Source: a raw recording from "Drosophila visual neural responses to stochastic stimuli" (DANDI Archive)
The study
The authors manipulate ion channel expression in single cell types of the fly's motion-detection circuit to ask how the timing of excitatory and inhibitory inputs relates to the speed tuning of the direction-selective neurons T4 (light edges) and T5 (dark edges).

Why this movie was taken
It is one recording of many, from a female fly labelled as a genetic control (CT1 driver, no manipulation), for comparison with flies in which a cell type is altered. T4 and T5 neurons in the optic lobe of the living fly express GCaMP6f (brighter when calcium rises) and are imaged by two-photon microscopy (930 nm). Left panel: fluorescence. Right panel: dF/F against each pixel's 25th percentile in the clip, from -53.3% (black) to +434.3% (white). The session used visual stimuli including random gratings, but what was shown during this clip is not stored. The clip is the first 780 of 12762 raw frames, 4 averaged per frame (about 0.31 s each), 0 to 59.69 s, assuming 13 Hz (the series header says 3 Hz, taken as an error). Smoothed by 1 px. Frames appear already motion-corrected; jumps and black margins can remain. Horizontal stripes or uniform flicker are probably stray stimulus light. Scale not recorded; orientation may be rotated or mirrored.

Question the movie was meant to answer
Does calcium in T4 and T5 neurons of a control fly change during a visual stimulus session, and if so where, when and for how long?

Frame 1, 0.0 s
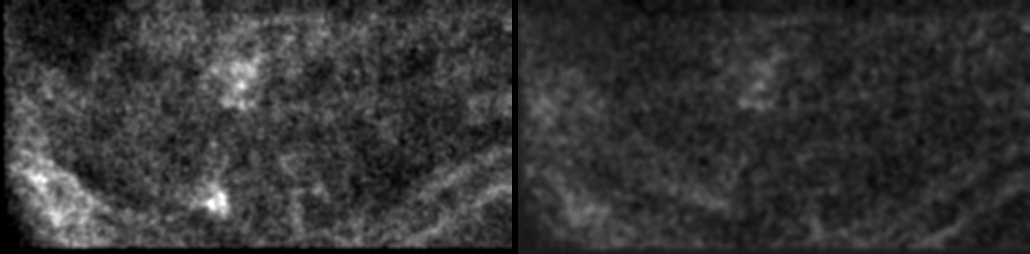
T4 and T5 neurons compute the direction of local motion in the fly's optic lobe. From other work, T4 dendrites in the medulla and T5 dendrites in the lobula combine inputs from neighbouring columns with different timing, so each cell responds best to one direction, and four subtypes per class send axons to four lobula plate layers, each layer representing one direction (PMC7069908). CT1, a large GABAergic amacrine cell, supplies part of the inhibition (PMC8371135). This fly carries the CT1 driver but no channel manipulation, so its calcium responses should show the unaltered circuit. GCaMP6f should brighten when preferred motion depolarizes these neurites and opens calcium channels.

The T4/T5 population is already mildly active as the clip opens. Calcium is about 70% above baseline in the mottled wedge at one edge, probably densely packed neurites or cell bodies, and in a deeper patch of neuropil, with weaker dF/F in a curved strand between them and in the thin, roughly parallel bands at the opposite edge, perhaps neuropil layers or fibre tracts. The brightest spot, near the margin, is only about 40% above baseline, so dense label explains most of its brightness. One frame cannot show whether a stimulus is on.

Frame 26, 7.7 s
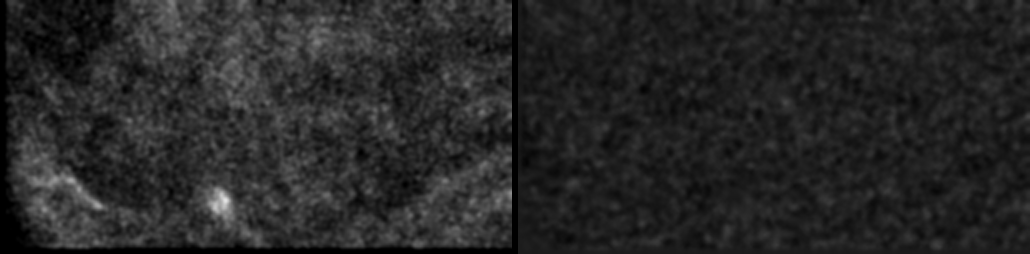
The T4/T5 population finishes a brief, widespread response within about the first second, then rests. Calcium is still rising as the clip begins: at 0.3 s the wedge reaches about 115% above baseline and the deeper patch about 90%, with smaller rises in the bands opposite. The neurites then lose roughly half of that signal every 0.4 to 0.5 s, the wedge falling to about 25% by 1.2 s, and dF/F stays near baseline through 7.7 s. This decay suits GCaMP6f losing calcium as neurites repolarize and pumps clear the ion.

The marginal spot keeps its position within about one recorded pixel while the wedge and patch dim, so sideways movement cannot explain the fall; a small change of depth could add to it. The response was probably under way before imaging started, or began with it, perhaps at stimulus onset. The wedge's thin inner strand and the marginal spot stay visible without dF/F, which supports dense label or steady resting calcium there. During the following six seconds either no effective motion is shown, or it does not drive these neurites.

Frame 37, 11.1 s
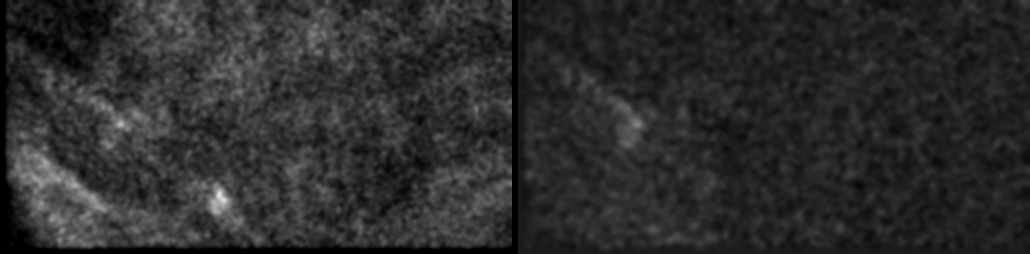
A thin, fibre-like process and its lumpy end, between the wedge and the deeper neuropil, carry a brief calcium signal. They emerge faintly at 8.3 s, stay strong from 8.6 to 9.5 s, at up to about 130% above baseline on average, fall to about 35% by 10.5 s and partly return at 11.1 s. One neurite or a small bundle probably depolarized, its end swellings perhaps being synaptic, and pumps then cleared the ion at a rate GCaMP6f could follow.

The rise is not confined to it, and it is ordered. The bands opposite rise first and peak at 8.9 s, the fibre peaks at about 9.2 s, and the wedge and its inner strand follow at about 9.5 to 9.8 s, reaching about 60%. Such staggering could reflect motion crossing different receptive fields, although no front sweeps from the wedge toward the bands. The marginal spot stays within about one recorded pixel and shows almost no dF/F, so sideways movement is not the cause; a small change of depth is not excluded. Most of the neuropil between these structures remains quiet.

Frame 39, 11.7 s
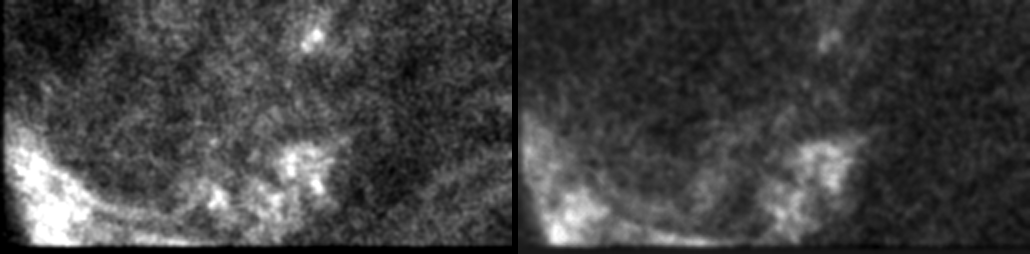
T4/T5 neurites now respond strongly, in an orderly sequence. The lumpy process active at 11.1 s has faded by 11.4 s, as calcium rises at the top of the wedge, along the curved inner strand and in the neuropil beside the marginal spot. By 11.7 s dF/F peaks at the wedge's outer corner, in a second strand nearer the margin and in a patch farther along, while the first strand fades. A separate deeper spot also appears.

Because wedge, strand and patch shift outward together, the strands probably link two arbors of the same columnar neurons, perhaps dendrites and axon terminals. From other work, these neurons are arranged retinotopically, so a moving edge could recruit neighbouring columns in turn.

The marginal spot stays in place, and dF/F barely changes in the bands opposite. This weakens the earlier focal-shift explanation without excluding it. The stimulus remains unknown.

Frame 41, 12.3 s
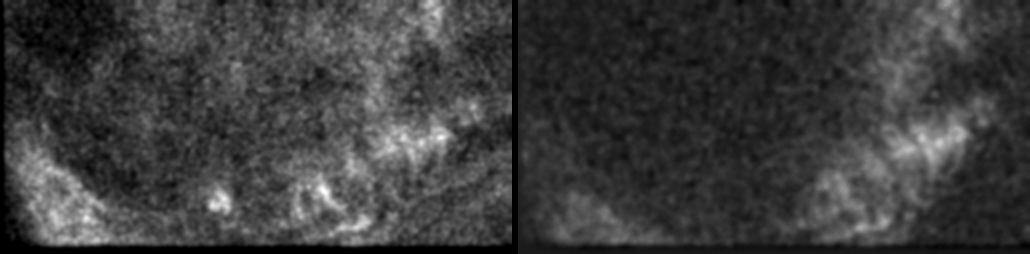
Calcium activity sweeps on through the T4/T5 arbors, leaving the wedge and recruiting neuropil progressively nearer the bands opposite. By 12.0 s the wedge and outer strand have dimmed, while one compact, elongated profile in the patch saturates the dF/F scale. By 12.3 s that profile has collapsed, the strands are almost silent, and dF/F is strongest farther along, in a row of short processes set roughly across the direction of travel, perhaps terminals or dendrites of neighbouring columns.

The deeper spot broadens and advances the same way, so two separate zones carry parallel fronts. This supports one stimulus crossing two retinotopic maps, possibly two neuropils or layers, although a wave spreading within the tissue cannot be excluded. The marginal spot holds still without dF/F, again arguing against gross movement.

The saturated profile lasts about one averaged frame, probably an intense response in a few neurites; its rapid fall is compatible with calcium clearance, but a brief shift in focus could have sharpened it.

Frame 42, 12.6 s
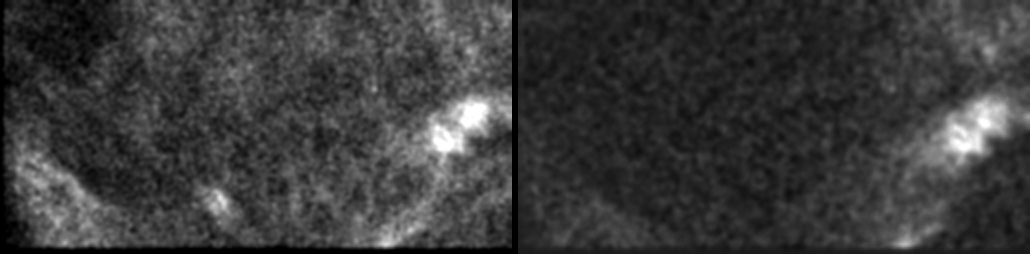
The calcium front reaches the far end of the neuropil and concentrates in a few neurites. The row of short processes active at 12.3 s gives way to two adjacent, lobed profiles just ahead of it that saturate dF/F, while the patch behind falls to less than a fifth of its peak. The two lobes could be arbors of neighbouring columns responding almost together, their internal lumps perhaps dendritic branches or terminal swellings; single cells cannot be resolved.

A faint strand runs from these profiles to a short bright streak at the margin, which has also advanced. This repeats the earlier strand-and-arbor pattern and supports linked compartments of the same columnar neurons.

The deeper zone is weaker but has not stopped: a broad area there remains raised, up to about 190%, and has moved toward the far end with the main front. The wedge is still clearing calcium, at about 50% above baseline. Compact saturation, also seen at 12.0 s, now recurs farther along the path, and the marginal spot has barely moved, so a chance focus shift is an unlikely cause.

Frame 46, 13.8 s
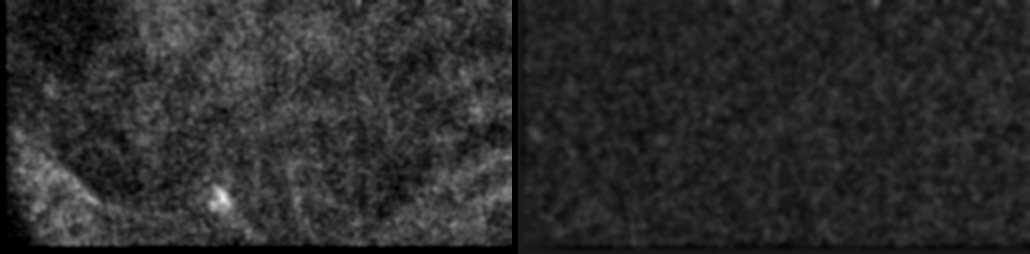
The calcium wave ends, and the T4/T5 population is back near rest within about a second. At 12.9 s the two saturated profiles have lost most of their signal, while weaker activity reaches the edge of the imaged field. A thin, elongated process in the deeper zone brightens at about the same level along the path, so the deeper front is still recruiting new neurites, which again favours one stimulus crossing two retinotopic maps.

By 13.2 s only faint traces remain in both zones and in the marginal streak, and by 13.5 s dF/F is nearly flat and stays so. The far neurites lose about half their signal in each 0.3 to 0.4 s, which suits GCaMP6f releasing calcium as pumps clear it, with no sustained depolarization or input afterward. The stimulus probably left the receptive fields of these neurites or stopped; the front may have continued outside the field. The marginal spot remains bright and in place without dF/F, so the decay is unlikely to be a loss of focus.

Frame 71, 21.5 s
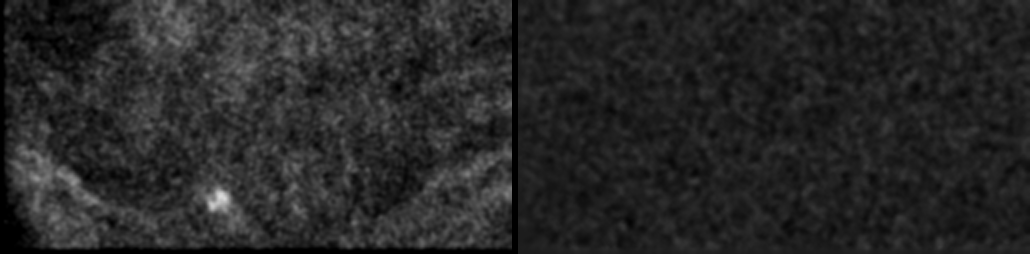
The T4/T5 population stays at rest for nearly eight seconds after the wave, with dF/F flat across the wedge, both zones that carried fronts, and the bands opposite. The neurites show no visible rebound or repeat response in the frames seen, so the wave probably depended on a transient input rather than self-sustaining activity. From other work, T4 and T5 respond weakly to static scenes or non-preferred motion, partly because inhibition opposes excitation. A blank or stationary screen, or motion these cells do not prefer, could therefore each explain the silence.

The wedge's inner strand, the marginal spot and the bands remain visible without dF/F, so their resting fluorescence reflects indicator density or steady calcium, which dF/F cannot separate. The strand did carry calcium during the wave, so it is both well labelled and responsive. Small changes in the bands' texture are no larger than frame-to-frame noise or slight focus drift.

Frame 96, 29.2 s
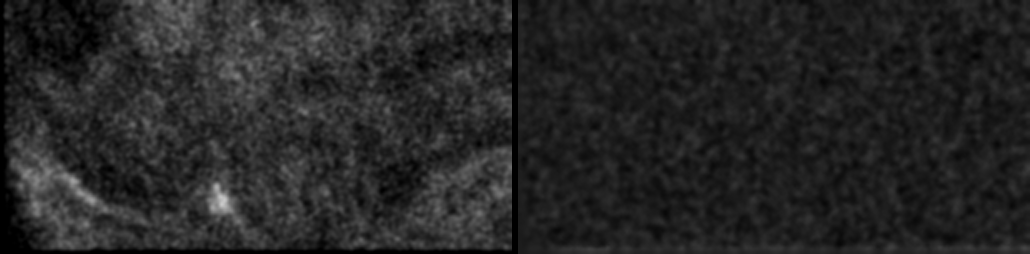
The T4/T5 population produces a second travelling calcium response, in the same direction as the first. A lumpy process beyond the wedge is faintly raised at 22.5 s and peaks at 23.1 s, when a thin, straight fibre passes from it toward the strand; this is not the fibre active near 9 s. By 23.7 to 24.0 s both are nearly silent, and calcium has risen in branched neuropil past the marginal spot, with a weaker streak in the deeper zone. Activity peaks at the far edge and in the bands at 24.9 s.

The even advance fits neighbouring retinotopic columns being recruited in turn. Four other control recordings in this dataset also carry fronts near 12 and 24 s, so a shared visual stimulus is much likelier than a spontaneous wave. This response is weaker than the first and the wedge stays at baseline, so a different stimulus or fewer preferred-direction neurites may be involved.

After the front has passed, a compact spot at the inner edge of the bands brightens on its own, strongest at 26.2 s, while the lower bands stay raised. These neurites may be slower or receive later input. The population is quiet again by about 27 s. The marginal spot keeps its place, arguing against movement.

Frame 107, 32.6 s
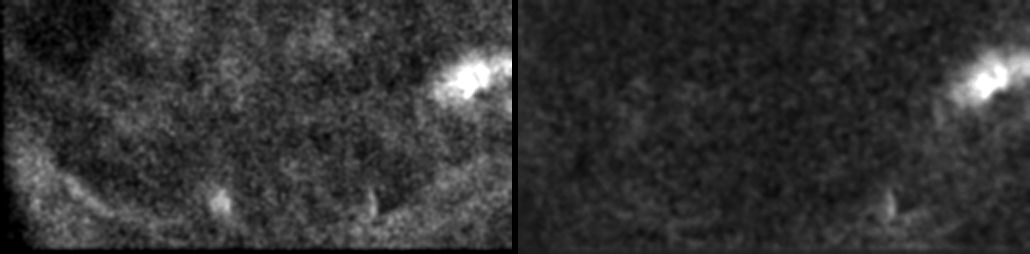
The T4/T5 population rests for almost three seconds, then a broad group of neurites at the far end of the deeper neuropil responds abruptly. dF/F there is flat through 31.4 s, shows at most a doubtful trace at 32.0 s and reaches the top of the scale by 32.6 s, so calcium rose in about 0.6 s or less. A short, upright process nearer the margin, at the inner edge of the bands, rises weakly at the same time. The two may be compartments of the same columns or parts of two maps, as proposed for the first wave.

No activity first crosses the wedge or the middle neuropil in the frames seen, so this response begins where the earlier waves ended. Motion entering from the opposite side, a local stimulus or spontaneous activity could each explain that; direction cannot yet be read. The wedge's strand blurs slightly, suggesting some focus change, but the marginal spot stays put, so a large, local calcium rise remains the likelier cause.

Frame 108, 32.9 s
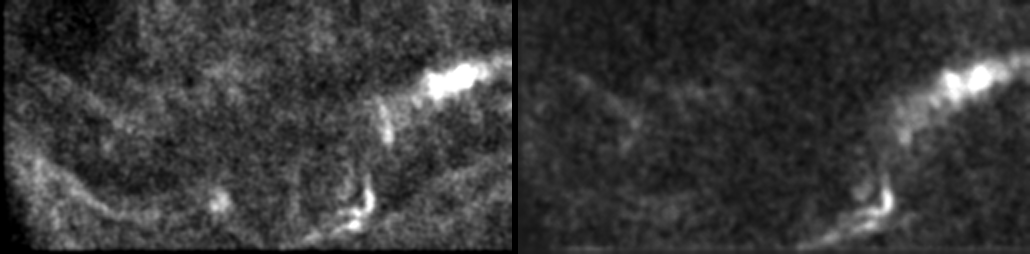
The T4/T5 response spreads from the far end of the deeper neuropil into neighbouring neurites within about 0.3 s. The strongest group stays saturated but now resolves into two lobed profiles, perhaps arbors of adjacent columns, with weaker dF/F trailing inward to a short process that was barely raised at 32.6 s. This spread runs opposite to the two earlier waves, so motion in another direction, driving other T4/T5 subtypes, is possible, but two frames cannot establish a travelling front.

The upright process beside the bands brightens strongly and now continues through a bend into a thin branch reaching the margin. Calcium has probably filled one neurite or a small bundle; its near alignment with the deeper process hints at linked compartments, though a gap remains.

A faint process beyond the wedge also gains dF/F, far from the main response. If real, this favours a wide-field or patterned stimulus, or separate spontaneous activity, over one edge. The wedge's strand looks sharp again, so some focus change may contribute, but cannot easily explain such large, local rises.

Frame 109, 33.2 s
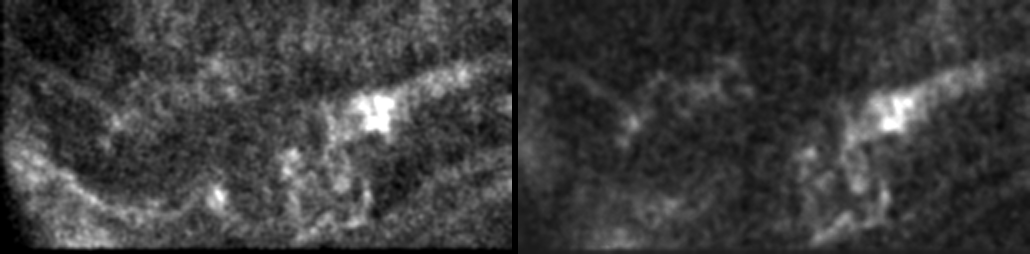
The T4/T5 population now carries a calcium front inward, opposite to the two earlier waves. The two lobed profiles saturated at 32.9 s fall to weak dF/F, while neurites just inward of them, barely raised then, become the brightest. Three successive frames with the same order strengthen the case for motion in another direction, probably recruiting subtypes that prefer it, though a spontaneous wave remains possible. The weak trail left behind fits calcium still being cleared.

The zone beside the bands changes in step: its upright process dims, and calcium appears in looped, lumpy profiles on its inner side. This parallel advance again suggests two retinotopic maps or linked compartments of the same columns.

The faint process beyond the wedge strengthens and is joined by a patchy chain, so that signal was probably real. Its distance from the front argues against a single narrow edge. The wedge also rises slightly, perhaps partly through focus change, but the marginal spot stays in place.

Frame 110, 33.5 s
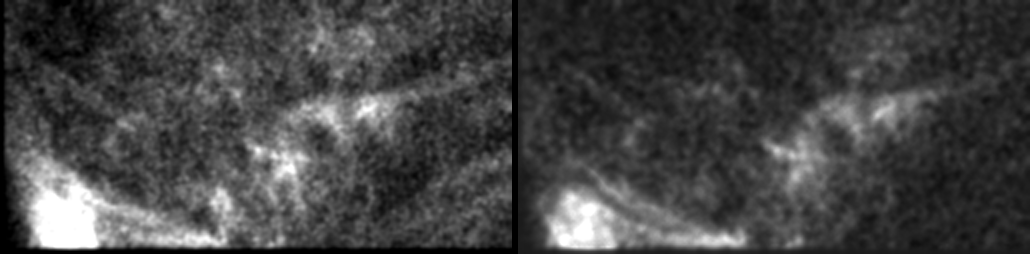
The inward calcium front moves on through the middle neuropil while the wedge responds strongly. The profiles brightest at 33.2 s dim to a modest arc, and a short branched process farther inward, beside the former looped profiles, gains dF/F. The upright process and margin branch largely clear. In about 0.3 s the outer corner of the wedge and a strand along the margin saturate, rising from about 55% to 270% above baseline on average.

This is probably a real response. The same outer corner and marginal strand lit up during the first wave at 11.7 s, to a similar brightness, and the inner strand and marginal spot still lie within about one recorded pixel of their usual place. The corner responds before the front has crossed the intervening neuropil, so it may hold another compartment of the columns already active, or view another part of the stimulus. A small change of depth could add brightness, and the abrupt flank of the saturated area suggests that some of the averaged raw frames differed, so the size of the rise is less certain than its presence.

The fibre beyond the wedge stays moderately raised.

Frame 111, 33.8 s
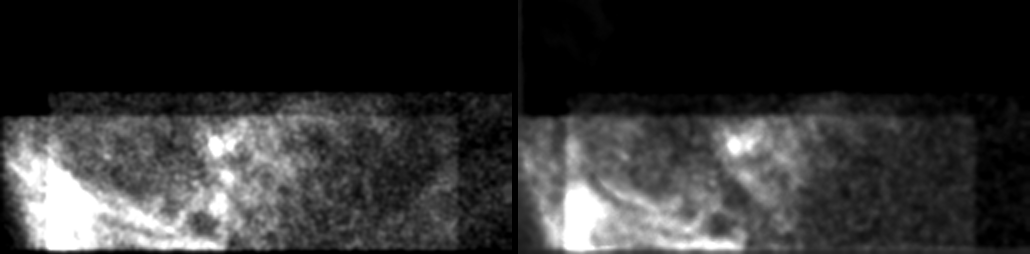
The inward front comes close to the marginal spot, and the wedge stays strongly active. Two compact profiles brighten in the deeper neuropil with a branched trail below them; they lie ahead of the front's position at 33.5 s, so they are probably the next neurites it recruits. Calcium climbs in the wedge's upper part, from about 50% to 150% on average, and in its inner strand to about 225%, while the outer corner stays near the top of the scale.

Part of the field, including the far end where the response began, is lost here because some stored raw frames were strongly shifted and then moved back. The animal may have jerked, or the original motion correction may have been misled by the strong, changing signal. In what remains, the strand and marginal spot lie close to their usual places, so dF/F there still compares mostly the same tissue. The inner and outer strands that stand out together also did so at 11.7 s, so they are probably separate neurites. Steps at the borders come from averaging frames that lost different parts, and a change of depth is not excluded, so amplitudes are only approximate.

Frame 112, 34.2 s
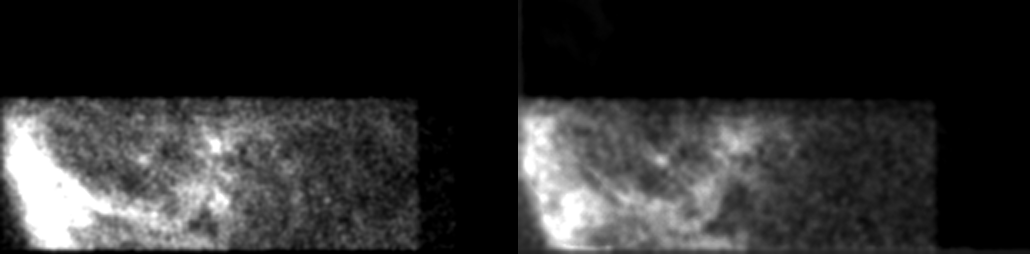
The calcium response now fills the wedge, and its upper part peaks last. The outer corner has begun to fall, from about 395% at 33.5 to 33.8 s to about 325%, while the upper part rises to about 350% above baseline. This reverses the first wave, in which the upper part led and the corner followed, so within the wedge too the recruitment order has turned around. Motion in the opposite direction, driving other subtypes, would explain both reversals.

The deeper neuropil beside the marginal spot keeps patchy dF/F, with one compact profile still bright, while the middle neuropil behind the front is back near 25%. Its neurites have probably cleared their calcium as the front left them.

A clean empty margin shows that all averaged raw frames lost the same parts, and the tissue that remains matches its usual position within a few display pixels. The broad, mottled brightness is therefore mainly calcium in densely labelled neurites or cell bodies, although a depth change may contribute. The far end and deepest neuropil are lost from view, so nothing can be said about them here.

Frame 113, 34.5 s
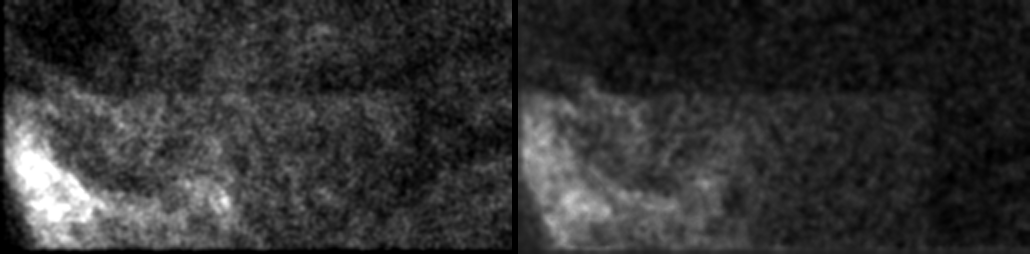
The T4/T5 response is decaying in every compartment it reached last. The wedge falls from about 290% to 170% above baseline within about 0.3 s, its inner strand from about 230% to 130%, and the compact profiles beside the marginal spot fade together. This loss resembles the wedge's decline after the first wave, when it halved in about 0.3 s between 12.0 and 12.3 s, so pumps clearing calcium from the neurites, followed by GCaMP6f, is the likeliest cause. A small return of the tissue in depth could add to it.

The fibre beyond the wedge rises slightly again, to about 85%, just as the wedge declines, so this neurite or bundle may receive input later than the wedge or a second input.

Tissue again fills the field, with a faint step where at least one averaged raw frame still lacked part of it. The far end, where the response began at 32.6 s, is back in view without raised dF/F, but its level here is lowered by the missing frame, so it can only be said that no strong activity remains there.

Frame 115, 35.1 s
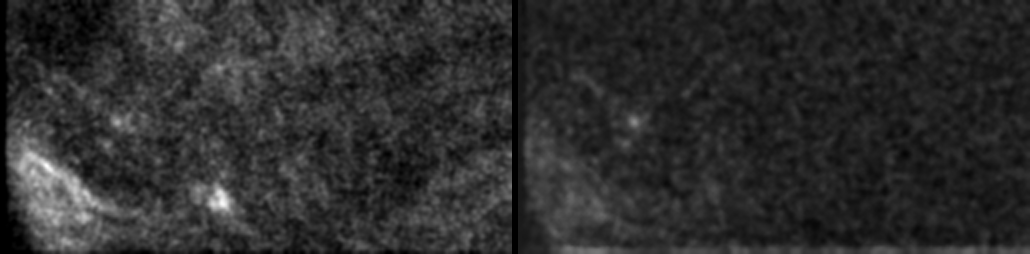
The last compartments of this response clear their calcium, and a thin fibre outlasts the rest. The wedge falls from about 100% at 34.8 s to 65% at 35.1 s, continuing the decline of the previous second. The fibre and its lumpy end beyond the wedge stand out clearly at 34.8 s; by 35.1 s only a spot and a short trace remain.

In place and shape it matches the process active near 9 s, and it was also raised from 32.9 s, as the inward front crossed the far neuropil. The fibre therefore probably belongs to one neurite or small bundle that took part throughout this response, rather than a structure drifting through focus. Its two maxima, about 33.2 and 34.5 to 34.8 s, recall its double rise at 9 and 11 s and could mean two separate inputs.

The marginal spot, the wedge's inner strand and the bands are sharp and in their usual positions, so the tissue is well aligned. The thin raised strip along the image margin follows the edge of the imaged field and is not a response.

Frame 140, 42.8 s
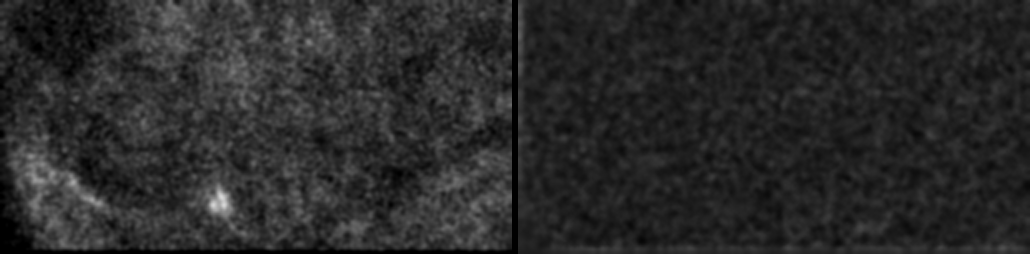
The T4/T5 population returns to rest and stays there for about six seconds. The wedge's remaining signal falls from about 65% at 35.1 s to about 25% by 36 s and then fades slowly to baseline, and the thin fibre beyond the wedge is silent from about 35.7 s. No other neurite shows a rise in any frame of this interval, so the strong response leaves no rebound and no lasting calcium elevation. The slow tail in the wedge suits the last calcium leaving a densely labelled region that had responded most strongly.

The marginal spot is compact and the bands opposite are visible, so this silence probably reflects low calcium rather than lost focus. The wedge's inner strand varies in sharpness and reach without a dF/F change, probably from slight focus drift.

As after the first wave, a blank or static screen, or motion these cells do not prefer, could explain the quiet.

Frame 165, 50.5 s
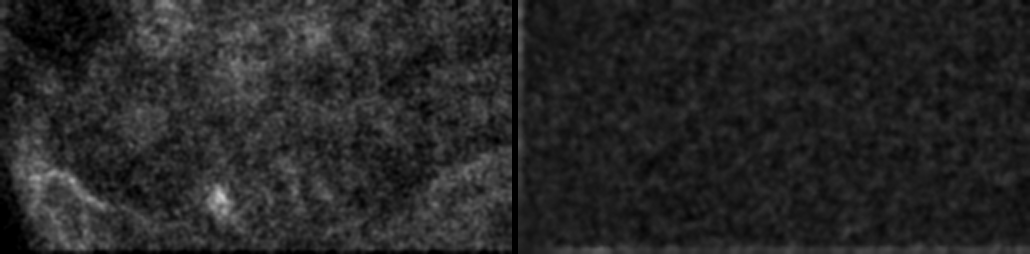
The T4/T5 population produces a fourth travelling response, and it runs inward like the third. It is preceded by a small process near the margin that brightens on its own at 43.1 to 43.7 s and nearly fades by 44.3 s. Calcium then rises at the far edge at 44.6 s, in far-end profiles and spots in the bands at 44.9 s, in an elongated, branched profile nearer the middle at 45.2 s, and in profiles still farther inward at 45.5 and 45.8 s. It is almost gone by 46.2 s, before reaching the marginal spot, and the wedge stays silent.

The orderly sequence fits columns being recruited in turn by motion opposite in direction to the first two waves. The front is much weaker than the third, as the second was weaker than the first, so each direction has now been met by one strong and one weak response, perhaps to two different stimuli. The compact spot in the bands is the one that brightened alone at 26.2 s.

Fronts have started about 10 to 12 s apart, and four other control recordings show activity at about 45 to 47 s too, which favours a shared visual stimulus over chance activity. The steady marginal spot argues against movement.

A small patch at the deep edge beyond the wedge responds locally from 48.3 to about 49.2 s, then the tissue rests.

